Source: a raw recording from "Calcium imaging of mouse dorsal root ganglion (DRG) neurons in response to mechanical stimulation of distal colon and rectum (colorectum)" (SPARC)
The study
Mouse colorectum, spinal nerves and DRGs (T12 to S1) were kept connected ex vivo in Krebs solution at 32–34°C. The colorectum was stimulated by distension, mucosal shear and chemicals, to characterize the chemosensitivity of its afferents and locate them among the ganglia.

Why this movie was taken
It is one of many recordings, not chosen for what it shows. It films the L5 DRG of mouse 20200923 (saline group) during graded colorectal distension (15 to 60 mmHg, read from the file name). VGLUT2 sensory neurons express GCaMP6f (brighter when calcium rises); only a small share of a ganglion's neurons serve the colon. Widefield. Left: fluorescence as deposited, reduced in size. Right: same field, aligned, each spot's rise over baseline relative to its surroundings (black none, white 6%), lightly smoothed in space and time. It hides field-wide changes; focus shifts, movement or debris can light it up, and rings or crescents when tissue shifts are probably dust. 175 frames, one in 7 of 1225, so brief events can be missed. No time stamps (complete recordings last about 30 to 35 s); stimulus onset and scale not recorded.

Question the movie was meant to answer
Do any neurons in this ganglion change calcium during colorectal distension, and if so, which and when?

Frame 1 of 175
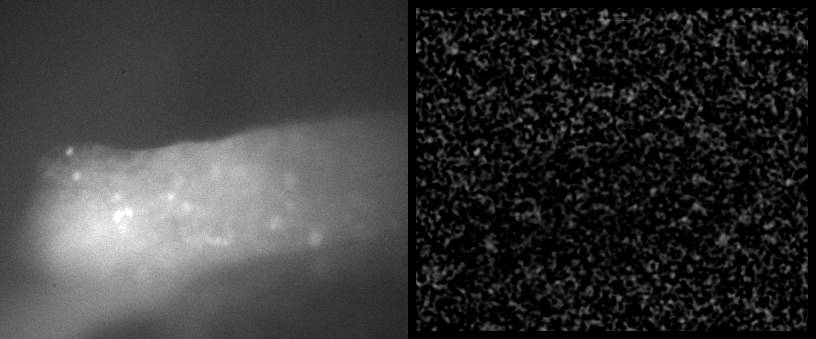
The L5 ganglion is a package of sensory cell bodies, each with one axon that splits toward the periphery and the spinal cord. In colonic afferents, wall stretch opens mechanically gated channels in the endings, and the resulting spikes travel along the nerve to the ganglion. Spikes that invade the soma open voltage-gated calcium channels, and GCaMP6f brightens within a fraction of a second, then fades over roughly a second or longer as calcium is cleared. Graded distension should therefore recruit low-threshold afferents first and high-threshold ones at noxious pressures. In mice, most colonic afferents sit in thoracolumbar (about T13–L1) and lumbosacral (L6–S1) ganglia, so L5 may hold few or none, most of its neurons serving hindlimb skin and muscle.

For now the ganglion shows no identifiable response. A dozen or so somata stand out from the diffuse glow of out-of-focus neurons and axons, some clustered near the brighter end, but this standing brightness does not mean they are firing: it could reflect strong expression, a superficial position or raised resting calcium in stressed cells. The change map carries the same fine speckle over the ganglion and the empty bath, which points to camera noise rather than calcium entry.

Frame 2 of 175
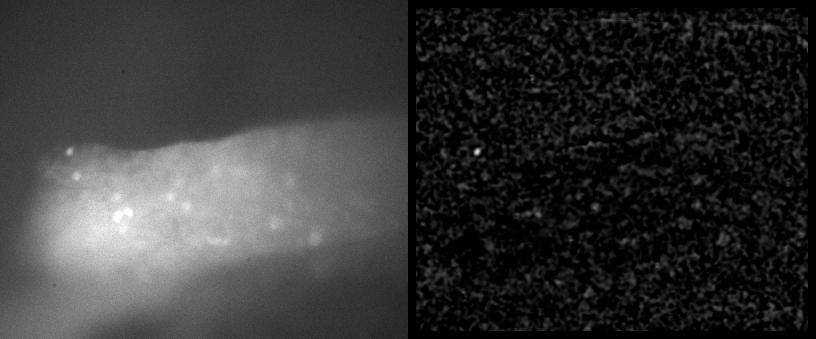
One small soma at the ganglion's brighter end, close to its upper margin, now reads clearly above baseline, making it the first candidate for calcium entry. It was already among the brighter specks in frame 1, so frame 1's "no identifiable response" may have passed over its beginning. If the rise is real, spikes probably invaded this cell body and opened its calcium channels. However, the cell is only about 4% more prominent than in frame 1, and its nearest bright neighbour gains about as much, so little sets it apart except that it stands against a darker background.

Refocusing is a strong rival explanation. The somata and surface fibres look slightly crisper than before, and the change map faintly traces the ganglion's edge and several other standing-bright cells, including the central cluster. A tissue edge cannot fire, so at least part of this change is movement or focus, to which a small, bright, superficial cell would be especially sensitive. A transient that decays while the focus holds would favour firing. Without the stimulus onset, neither reading links this cell to the colon.

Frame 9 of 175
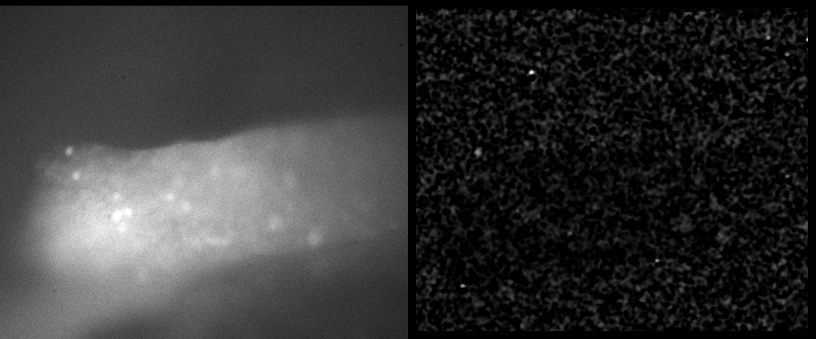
The ganglion is pulled sideways at frame 8 by about the width of its small upper soma and stays there: sharp points light up in the empty bath where dust specks sit, so they are not neurons. Recordings of this ganglion at two other depths shift at the same frame, which ties the pull to the stimulus programme rather than to drift. Distension tugging on the attached nerve is therefore the likeliest cause, and this is probably the start of the first pressure step, although no pressure trace confirms it.

The small soma near the upper margin stays above baseline until the shift, then dims. That could suit calcium being pumped out after a short burst, but its image widens as its peak drops, while its total light changes by only about 1%. Defocus spreads a cell's light in this way, whereas falling calcium should reduce it. The central somata soften too, and the faint rises in a mid-ganglion cell and along the tissue edge fade, as expected if the ganglion moves through the focal plane. No neuron shows a convincing response at this onset.

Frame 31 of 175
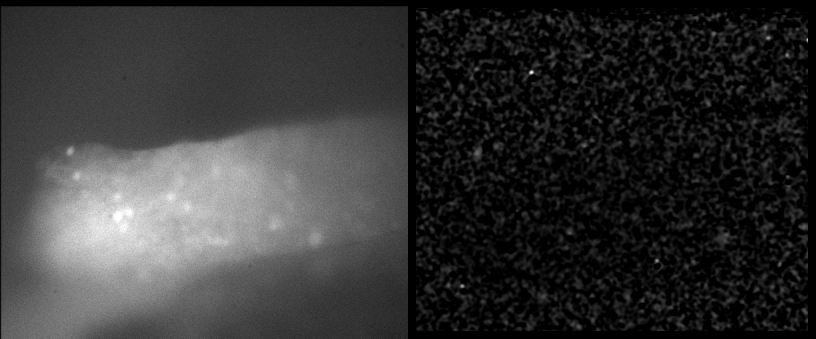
No neuron in the ganglion produces a clear calcium transient over this interval, roughly four seconds if the recording lasts 30 to 35 s, while the ganglion stays at its new position. If the displacement is the first distension step, then no cell in focus behaves as a low-threshold afferent with a detectable tonic response to it.

The small soma near the upper margin lingers faintly above baseline, flickering with no sharp onset. Sustained low-rate firing could hold calcium slightly raised, but the large bright soma at the opposite margin also glimmers faintly and intermittently. Small focus changes affecting bright cells explain both more simply.

The sharp points in the bath persist, so the pull is sustained rather than a brief twitch, as a held pressure would produce. The standing-bright central cluster shows no rise. These neurons may be below threshold, may serve tissues other than the colon, or may lie too deep for their calcium signals to be seen.

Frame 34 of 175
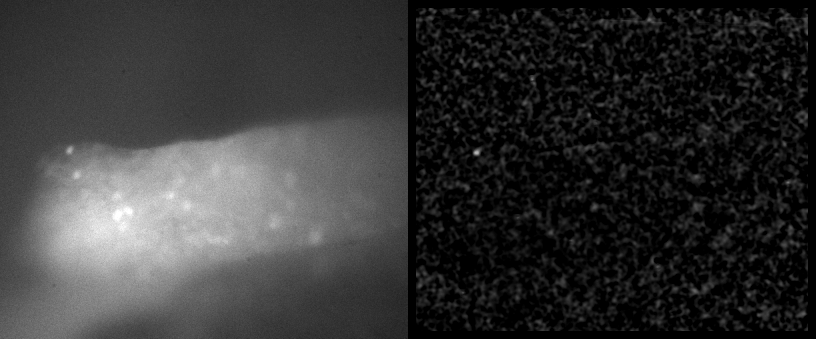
The ganglion springs back to its starting position at frames 33 to 34, about five seconds after it was displaced if the recording lasts about 35 s. Distension in this kind of preparation has been delivered in 5-second steps (PMC6513768), so the return probably marks the release of the first step, as the stretched colon lets go of the nerve.

The small soma near the upper margin brightens again with the return, building into a compact spot. Renewed spiking could do this, and its bright neighbour shows no matching rise. But the dust points in the bath fade, the soma's image becomes narrower, and its total light does not rise, so refocusing is the better explanation. A standing-bright cell farther along the ganglion and the nearby tissue edge also lift very faintly, barely above noise.

An afferent excited by stretch should be active during the pull rather than after it, so this timing also argues against a distension response, though not against discharge on release. No new neuron clearly responds.

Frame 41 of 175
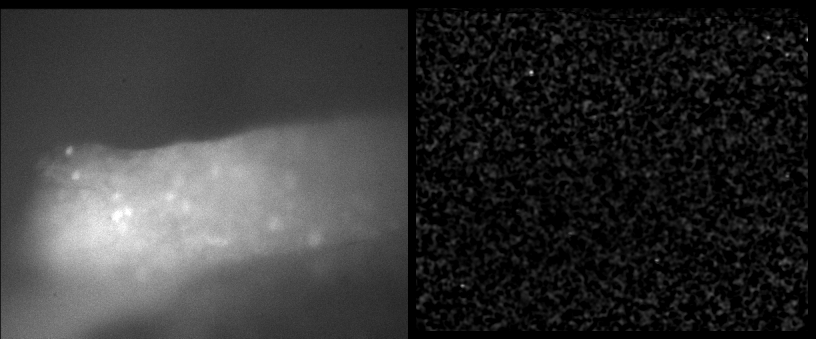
The ganglion is pulled away a second time at frames 40 to 41, about one and a half times as far as before, probably as the next and higher distension step inflates the colon. The small soma near the upper margin loses its rise at the same moment. A neuron that stopped spiking would dim as pumps cleared its calcium, but this cell's image widens while its total light barely changes, so its light has been spread by defocus rather than lost.

The ganglion's upper edge brightens as a thin line shortly before the pull, then vanishes. By the end, the central somata are softer and the dust points have returned in the bath.

This soma has now been bright twice when the tissue was sharp and dimmed twice as it blurred, which makes displacement through focus the better explanation. No other neuron responds at the onset of this step, so no colonic afferent is identified yet.

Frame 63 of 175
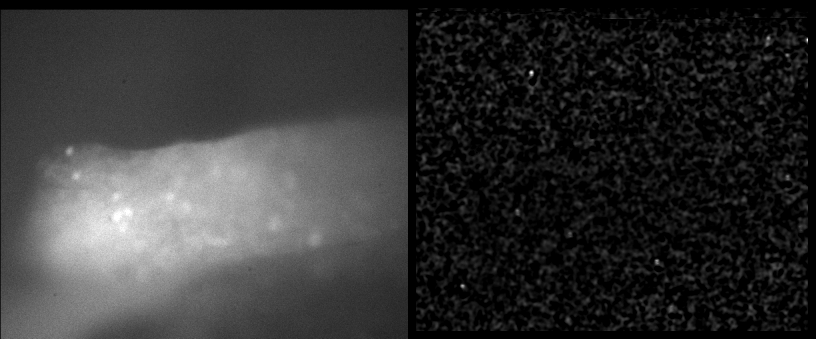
No neuron in the ganglion shows a convincing calcium transient over this interval, roughly four seconds if the recording lasts 30 to 35 s. The small soma near the upper margin stays at background, its bright neighbour shows no rise, and the rest of the ganglion only flickers at the level of the empty bath. Any spiking in these cells therefore brings in too little calcium to detect, or none.

One tiny point beside the central cluster flickers above the noise and is a little clearer by the end. Calcium entry into one cell there cannot be excluded, but the point is smaller than a soma and resembles the persistent dust points in the bath, so displaced dust over the tissue is more likely.

The ganglion apparently remains displaced, and its somata and margin soften slightly by the end. The small soma's silence while the tissue stays displaced fits the focus explanation, though a silent neuron would look the same.

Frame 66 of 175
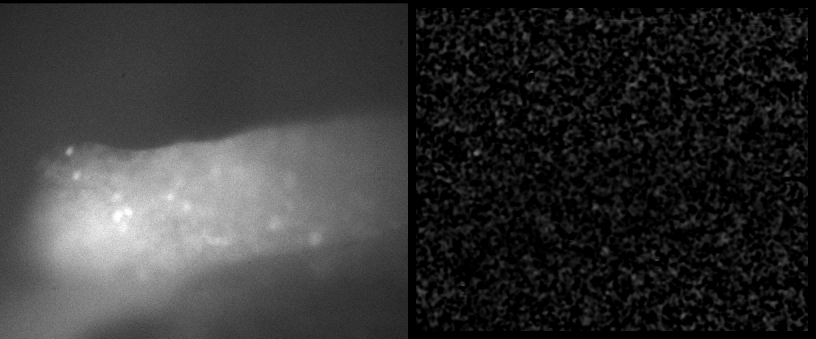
The ganglion moves back toward its earlier position at frames 65 to 67, again about five seconds after it was displaced, and no neuron shows convincing calcium entry. A pull of the same length as the first suggests that a second timed distension step has been released. The dust points in the bath fade together, and the tiny point beside the central cluster disappears with them, which supports displaced dust rather than a firing cell.

As the tissue sharpens, the small soma near the upper margin regains about 7% of its contrast within a frame. Its bright neighbour and the central cluster regain similar proportions over the return, but they sit in a brighter haze, so the change map hardly shows it. A gain shared by several somata at the moment of refocusing adds to the case against spiking in this one.

Colonic stretch could in principle both tug the nerve and excite this neuron, but then it should be brighter during the pull, and it is dimmer. No colonic afferent is identified.

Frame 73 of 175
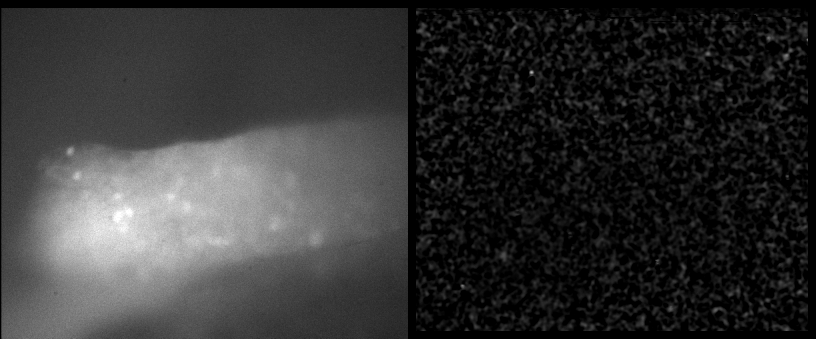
The ganglion is pulled away a third time at frame 73, jumping within one frame and going farther than before. The pulls now begin at frames 8, 40 and 73, each larger than the last. A staircase of this kind suits graded distension transmitted along the nerve, whereas perfusion or spontaneous contractions have no evident reason to grow in step.

The small soma near the upper margin holds only a weak rise for about a second, if the recording lasts 30 to 35 s, then returns to background as the central somata soften and the dust points reappear in the bath. This third coincidence with focus makes firing less likely still. The ganglion's upper edge again brightens briefly as a thin line.

A faint, roughly soma-sized patch appears near the lower margin of the brighter end with the jump. A neuron responding to the new pressure could look like this, but it is barely above noise and begins with movement, so only its later course can make it a candidate. No colonic afferent is identified.

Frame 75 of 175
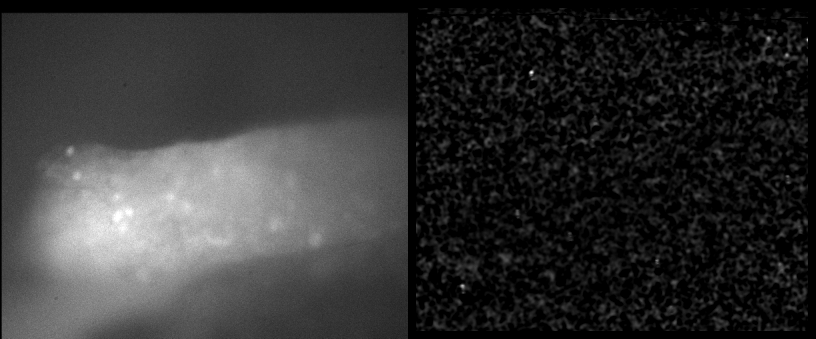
The ganglion completes its third pull, and no neuron shows a convincing calcium transient over this interval, about a third of a second if the recording lasts 30 to 35 s. The small soma near the upper margin and its bright neighbour stay at background, and the central cluster softens slightly as the ganglion moves away from its sharp position.

The tiny point beside the central cluster reappears, with similar points elsewhere over the ganglion, as the dust points in the bath strengthen. Their shared return, after vanishing together at frame 66, strengthens the dust explanation: a firing neuron has no reason to follow specks in the bath.

The faint patch near the lower margin of the brighter end peaks and already begins to weaken. Brief calcium entry into one neuron as the pressure steps up could look like this, but it exceeds the noise only slightly and coincides with the movement, so displacement of blurred tissue remains as likely. A second faint patch, at a blurred soma farther along that margin, is just emerging. No colonic afferent is identified.

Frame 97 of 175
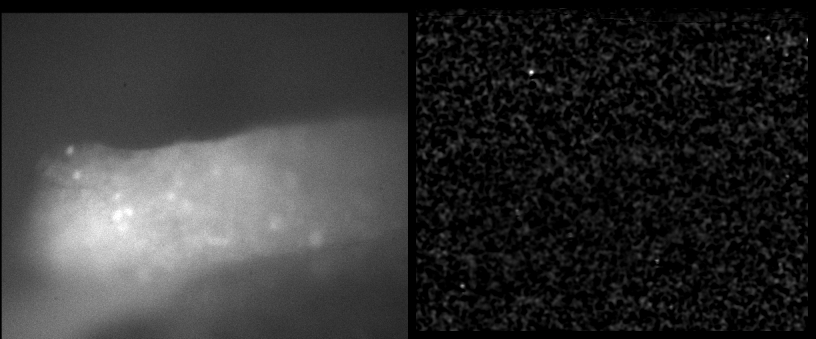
The ganglion is held displaced to the end of this interval, roughly four seconds if the recording lasts 30 to 35 s, as a maintained third distension step would hold it. No neuron shows a convincing calcium transient. The small soma near the upper margin, its bright neighbour and the central cluster all stay at background, so any spiking brings in too little calcium to detect.

The patch near the lower margin that appeared with the pull sinks into the noise within about half a second. One brief burst is possible, but at this strength it cannot be separated from movement.

A blurred soma farther along the lower margin is faintly raised through much of the interval, flickering close to noise. A deep afferent firing tonically to distension would behave like this. So would a cell below the focal plane that is lifted toward focus while the colon pulls, and the upper somata lose focus at the same time, which favours such a tilt. The remaining silence cannot separate unstimulated colonic afferents from neurons serving other tissues.

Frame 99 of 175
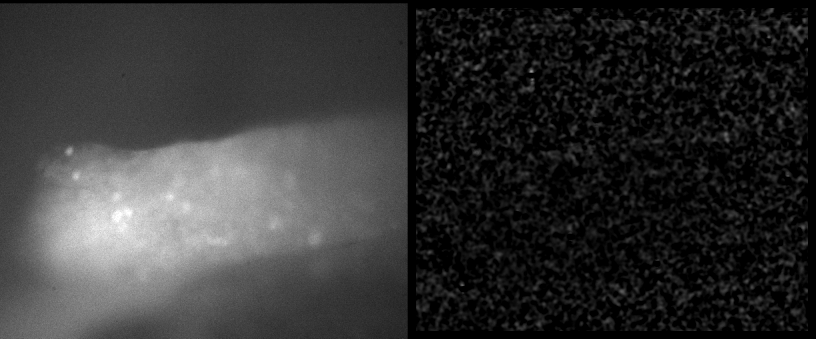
The ganglion springs most of the way back at frames 98 to 99, again about five seconds after it was pulled, and no neuron shows convincing calcium entry. The dust points in the bath and over the tissue fade almost together, while the upper and central somata look crisper. A third pull of the same length, larger than the first two, is what a third timed step of distension would give.

The small soma near the upper margin regains about a tenth of its contrast as the tissue returns, just as on earlier returns, although the change map is slow to show it. Its rise therefore keeps following refocusing. The blurred soma at the lower margin loses its faint rise at the same time, so the two cells swing in opposite directions, as expected if one leaves the focal plane when the other approaches it.

A faint spot over the ganglion's dimmer part appears only at the end, barely above noise, and does not establish firing.

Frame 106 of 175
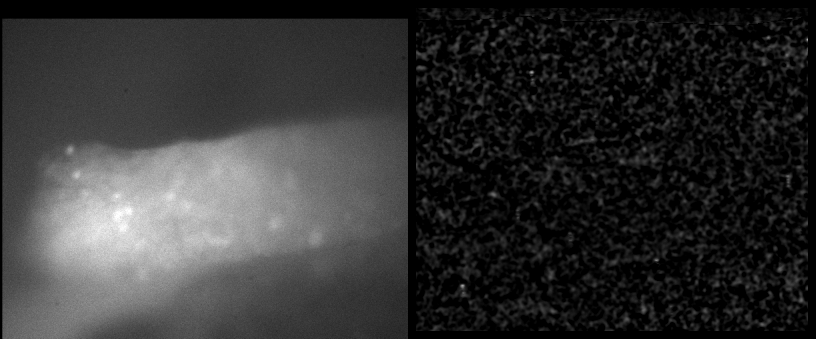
The ganglion rests near its starting position for about a second (if the recording lasts 30 to 35 s), then jumps away within a single frame, about 0.2 s, farther than in any earlier pull. No neuron in sharp focus shows a convincing calcium transient. The recording's own border and the dark bath specks shift together at the jump while the somata stay registered. That confirms real tissue displacement, and that the sharp points reappearing now are specks, including a tiny one between the upper and central somata. The jump probably marks a fourth and highest distension step.

The small soma near the upper margin stays bright until the last frame before the jump, then loses about a fifth of its contrast in that one frame. Calcium cannot be cleared from a soma so fast or so exactly with the movement, so this loss is defocus.

The blurred soma at the lower margin brightens in the same frame. Firing at the pressure onset and lifting toward focus both predict that timing. The faint spot in the dimmer part does not persist.

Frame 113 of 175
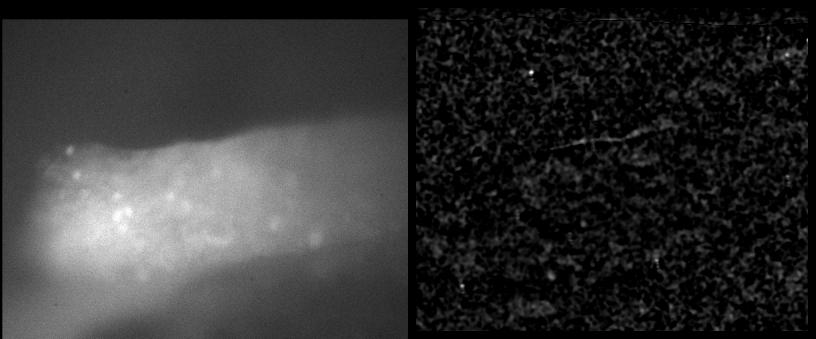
The ganglion is held in its largest displacement over this interval, a little more than a second if the recording lasts 30 to 35 s, creeping only slightly farther. No neuron in sharp focus shows convincing calcium entry. The bath specks strengthen within a frame or two and then hold, while the upper edge keeps a thin bright line throughout, longer than its earlier brief flashes. The somata soften.

The small soma near the upper margin now reads as a dark centre with a faint, incomplete rim. Defocus spreads a cell's light outward in this way, whereas falling calcium should mainly dim it in place; its total light stays nearly unchanged.

The blurred soma at the lower margin of the brighter end stays raised as it was from the moment of the jump, more strongly than in the previous pull, with a diffuse patch beside it. A high-threshold afferent would grow with pressure in this way. But its image becomes narrower rather than higher, as when a deep cell moves toward focus, so movement remains likelier. Its behaviour at the next return will help to separate these.

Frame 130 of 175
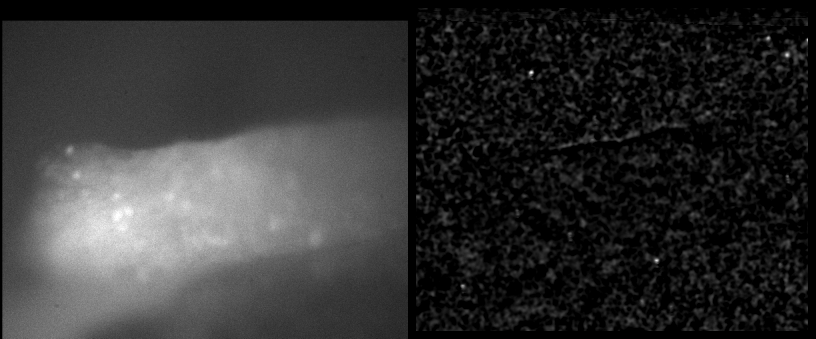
The ganglion stays at its largest displacement for the whole of this interval, roughly three seconds if the recording lasts 30 to 35 s, with the bath specks and the thin upper edge lit until close to the end. This is the sustained pull expected from a held pressure, and no neuron in sharp focus shows a convincing calcium transient during it. The upper somata remain soft throughout.

The blurred soma at the lower margin stays raised for nearly the whole hold, weakening slightly toward the end. A tonically firing high-threshold afferent with a little adaptation could look like this. The patch beside it and the upper edge are lit over the same period, however, and a recording of this ganglion at another depth shows several blurred cells along this margin lighting together during its largest pull. That shared behaviour favours tilt through focus over firing in one cell, without excluding a calcium contribution. The small upper soma keeps its dark centre. No colonic afferent is identified.

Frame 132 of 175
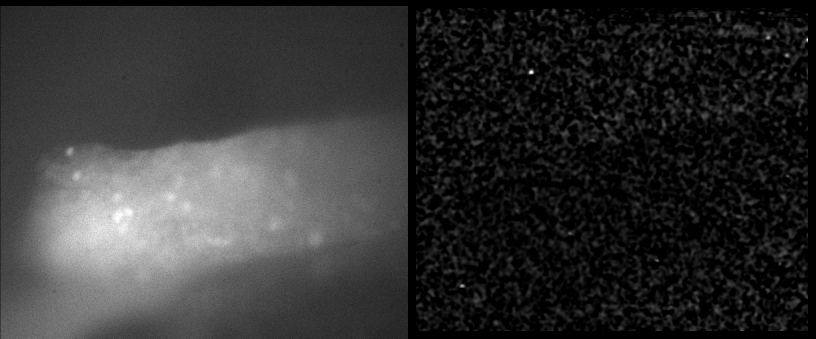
The ganglion returns most of the way toward its earlier position within about 0.4 s (if the recording lasts 30 to 35 s), about five seconds after the jump, and no neuron shows convincing calcium entry. The recording's border shifts back, mostly in the first half of the interval. The thin line along the upper edge disappears, and several specks fade, though one in the bath stays bright.

This is the fourth pull of equal length, each larger than the one before. A published protocol for this preparation uses 5-second steps of 15, 30, 45 and 60 mmHg (PMC6513768), which matches in number, length and order, so the release of the highest distension step is the best explanation.

The small upper soma regains nearly a fifth of its contrast with the return, but the map hardly shows it, because bleaching has by now lowered the cell's light by about a tenth. The blurred soma at the lower margin falls over the same frames. Afferent firing could stop with the pressure, but a loss this close to the movement favours focus.

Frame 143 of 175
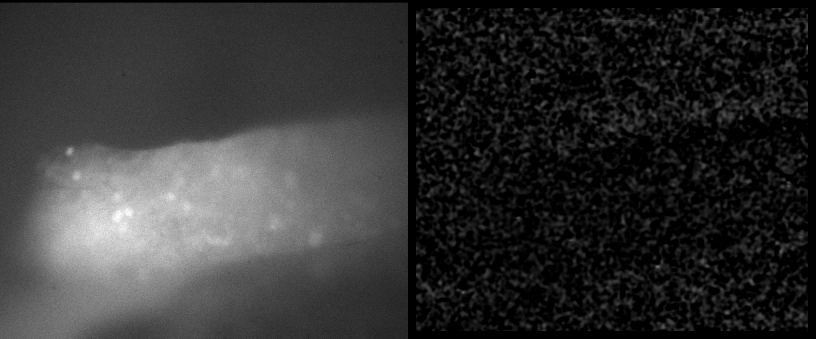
No neuron in the ganglion shows convincing calcium entry over this interval, about two seconds if the recording lasts 30 to 35 s. The ganglion completes most of its return slowly: the remaining bath specks stay lit for about half a second, then fade into the noise over about another half second, and the recording's border keeps creeping the same way. Slow recovery after the largest pull suits stretched tissue relaxing, probably the colon emptying and the nerve regaining its length.

The small upper soma reads near background in the map, but it is crisp and has kept the contrast it regained at the return. It therefore still brightens in every sharp phase; bleaching has simply lowered its starting level. No further pull follows, as expected if the highest distension step is over.

The silence after release also matters, because no sharply focused neuron shows an after-discharge here. A faint band just outside the dimmer part's upper edge, with a darker strip inside it, probably reflects a slight shift or softening of that edge. No colonic afferent is identified.

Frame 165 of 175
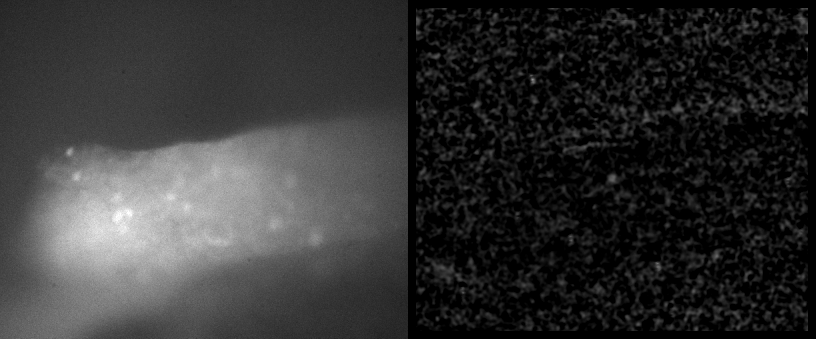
One neuron in the middle of the ganglion, not bright at rest, appears to admit calcium near the end of this interval. From frame 161 a compact, soma-sized spot stands above its surroundings, strengthening over about half a second if the recording lasts about 35 s and reaching about 3% of the local fluorescence. Spikes invading this soma would produce such a rise, and GCaMP6f is fast enough to report it.

The ganglion stays near its returned position for most of the interval, then makes a last small slip toward its starting place at frame 163, when the upper edge lights as a thin line. The spot starts about two frames before the slip. It also lacks the dark partner that shifted dust and cells leave beside them, and no other cell changes in this way, so movement explains it poorly.

The spot begins about six seconds after the last pull ended, so it is not a response during distension; spontaneous firing or delayed excitation are both possible. Whether it decays like calcium is still to be seen. The small upper soma brightens only within noise.

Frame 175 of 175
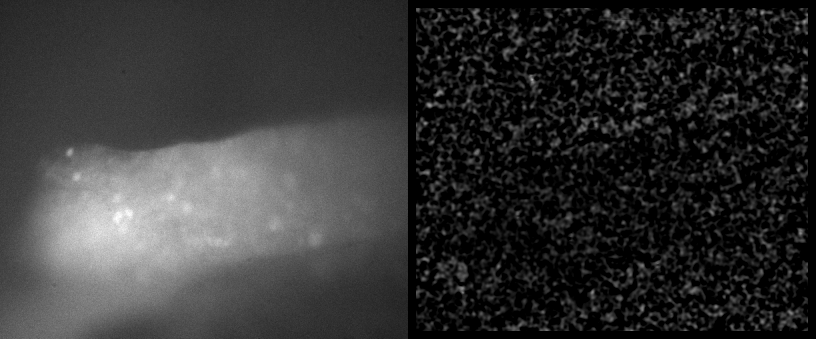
The mid-ganglion neuron's calcium signal fades over about a second (if the recording lasts about 35 s), nearing background by about frame 171, so it was raised for about two seconds in all. The ganglion keeps the small shift it made at frame 163 while the spot fades. A spot created by that shift should have stayed, so the decay favours calcium being cleared after a short burst of spikes. This is the movie's best calcium transient, though it is a single weak event and something drifting briefly through focus is not fully excluded. Spontaneous firing occurs in some DRG neurons of control mice (PMC11017743), and nothing here ties this cell to the colon.

The small soma near the upper margin builds a faint rise in the map, but its image also narrows slightly and its total light does not increase, so this again reads as focus. Noise rises across the whole final map. Its bright neighbour and the central cluster show no transient.

The movie therefore ends with no neuron clearly responding to distension, which fits a sparse colonic supply to L5 but does not exclude afferents that are deep or fire briefly.

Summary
Colonic stretch should open mechanically gated channels in afferent endings, and spikes reaching the DRG soma should admit calcium and brighten GCaMP6f. Here the L5 ganglion mainly moves. It is pulled aside four times, at frames 8–32, 40–64, 73–97 and 106–130, each for about 5 s if the recording lasts about 35 s, and each time farther, from about one small-soma width to about three. Recordings at two other depths of this ganglion shift at the same frames, and an S1 ganglion from another mouse also makes four growing pulls. This matches a published protocol of 5-second steps at 15, 30, 45 and 60 mmHg (PMC6513768), so the pulls very probably are the distensions. The small upper soma dims in every pull and recovers after it, but mostly by widening and narrowing; its total light only declines steadily, as bleaching would make it, so these changes are focus. One mid-ganglion soma, dim at rest, brightens from frame 161 and fades by about frame 171, some six seconds after the last step.

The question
Partly. No neuron shows a convincing calcium rise during distension. The mid-ganglion soma (frames 161–171) is the one probable transient, but it falls outside the steps. A blurred soma at the lower margin rises with the pulls, most clearly the third and fourth (frames 74–97 and 106–130), and more strongly with each. A tonic afferent would do this, but its image narrows and it mirrors the upper somata going out of focus, so movement is likelier. A faint spot at the third onset (frames 73–77) is near noise and is not repeated at the larger step. Earlier work found only 0.9% of lumbosacral colorectal afferents in L5, all high-threshold (PMC6513768), so silence is expected; deep or brief responses cannot be excluded.

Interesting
1. The ganglion's displacement works as a pressure record. Four equal, growing, synchronous pulls give the missing stimulus timing, and the slow recovery after the last suggests stretched tissue relaxing. Very sure of the steps, fairly sure of the cause. Test: synchronise the pressure trace; slacken the nerve.

2. The mid-ganglion soma probably fired a short burst at rest. It starts before the last small slip, leaves no dark partner and decays while the tissue stays put. Moderately sure that it is calcium; its link to the colon is unknown. Test: repeat distensions, and block conduction with lidocaine at the nerve.

3. The blurred lower soma could hide a high-threshold afferent. Low confidence. Test: image a calcium-insensitive red marker with GCaMP6f, or refocus on this cell, and see whether its rise with pressure remains.

